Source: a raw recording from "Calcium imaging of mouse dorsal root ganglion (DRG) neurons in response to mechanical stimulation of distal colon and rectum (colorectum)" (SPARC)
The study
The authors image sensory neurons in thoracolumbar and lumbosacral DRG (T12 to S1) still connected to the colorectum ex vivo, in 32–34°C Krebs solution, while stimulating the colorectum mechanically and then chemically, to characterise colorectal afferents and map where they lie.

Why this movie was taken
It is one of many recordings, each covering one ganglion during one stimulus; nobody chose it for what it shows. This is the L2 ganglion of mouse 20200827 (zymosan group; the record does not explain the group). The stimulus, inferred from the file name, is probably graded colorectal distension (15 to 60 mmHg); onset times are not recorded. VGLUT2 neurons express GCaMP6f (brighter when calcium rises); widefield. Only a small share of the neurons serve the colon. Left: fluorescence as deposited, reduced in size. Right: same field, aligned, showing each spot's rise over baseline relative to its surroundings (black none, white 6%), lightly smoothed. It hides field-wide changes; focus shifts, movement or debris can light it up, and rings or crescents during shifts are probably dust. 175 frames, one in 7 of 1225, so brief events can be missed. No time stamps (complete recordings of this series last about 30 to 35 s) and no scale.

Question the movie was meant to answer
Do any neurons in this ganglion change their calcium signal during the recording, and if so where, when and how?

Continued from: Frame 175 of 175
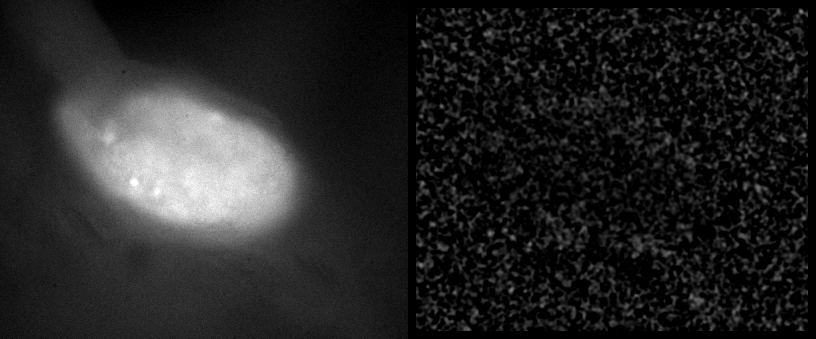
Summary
Sensory neurons in the L2 ganglion link peripheral tissue to the spinal cord. In colon-serving neurons, wall stretch should trigger spikes, which open voltage-gated calcium channels in the soma and brighten GCaMP6f as a compact, cell-sized disc. No soma did this detectably over the recording (about 33 s if it has the usual length). The few somata bright at rest stayed level with their surroundings to within about 1–2%.

What changed was the position of the tissue. The trunk began about a fifth of a soma's width from its mid-recording position and slid there between frames 38 and 66 (about 7–12 s). In step with it, a thin streak on one flank faded and a short line lit up two to three cell bodies further along. The whole ganglion shifted by a tenth of a soma over frames 104–108 (about 20 s). From about frame 110, flank, trunk and far-end tissue slid together; the trunk peaked two-thirds of a soma away at frame 129 (about 24 s), then sprang back by more than half within a second as the ganglion also jumped back. The trunk and flank had mostly recovered by frame 151, but the far-end strip had not. From about frame 125 the ganglion's overall glow rose by 1–2%, most along the margin opposite the flank.

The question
I saw no neuron change its calcium signal convincingly, so I can give no responding location or time. The search was sensitive enough to matter: a 5% cell-sized transient added to the recording always stood out and a 3% one usually did, and another ganglion of this series (L1, mucosal shear) shows clear round somata rising and decaying. In DRG somata single spikes usually exceed 3% and last 1–2 s (PMC6513768). The movie therefore argues against strong firing in superficial neurons, but not against deep cells, sparse or weak events, or a slow rise shared across the ganglion. Frames 57 and 108 show the quiet cell bodies. Frame 129 shows the strongest changes, which follow the flank and trunk borders beside dark gaps. Frame 175 shows no late somatic response. Silence at L2 may simply be anatomy: tracing in mice found distal colon neurons mostly at L6, fewer at S1 and T13–L1, and named none at L2 (PMC11263295). Because stimulus onset is unknown, this silence cannot be called insensitivity to distension.

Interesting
1. The flank streak tracked the trunk's position almost exactly through the first 105 frames, and another recording of the same ganglion shows the same pairing. A strand of sheath or surface tissue pulled by the trunk explains this well. The attached gut could supply the pull through distension or a spontaneous contraction, or bath flow could. I am confident of movement, but not of its cause. Synchronised pressure and gut video, with flow stopped in some trials, would test this.

2. A few somata stayed bright without detectable fluctuation. Strong expression, a shallow position, high resting calcium or damage could each do this. The brightness is clear, its cause is not. A calcium-independent reference label, a viability dye and a potassium challenge would help separate these.

3. The ganglion brightened slowly late in the recording, whereas the other recording of it only faded. Fine texture sharpened at the same time, so tilt or focus drift is likelier than a diffuse calcium rise or swelling, and my confidence is low. Repeated z-stacks with a structural label, then sodium-channel block with tetrodotoxin (some DRG channels resist it), would help.

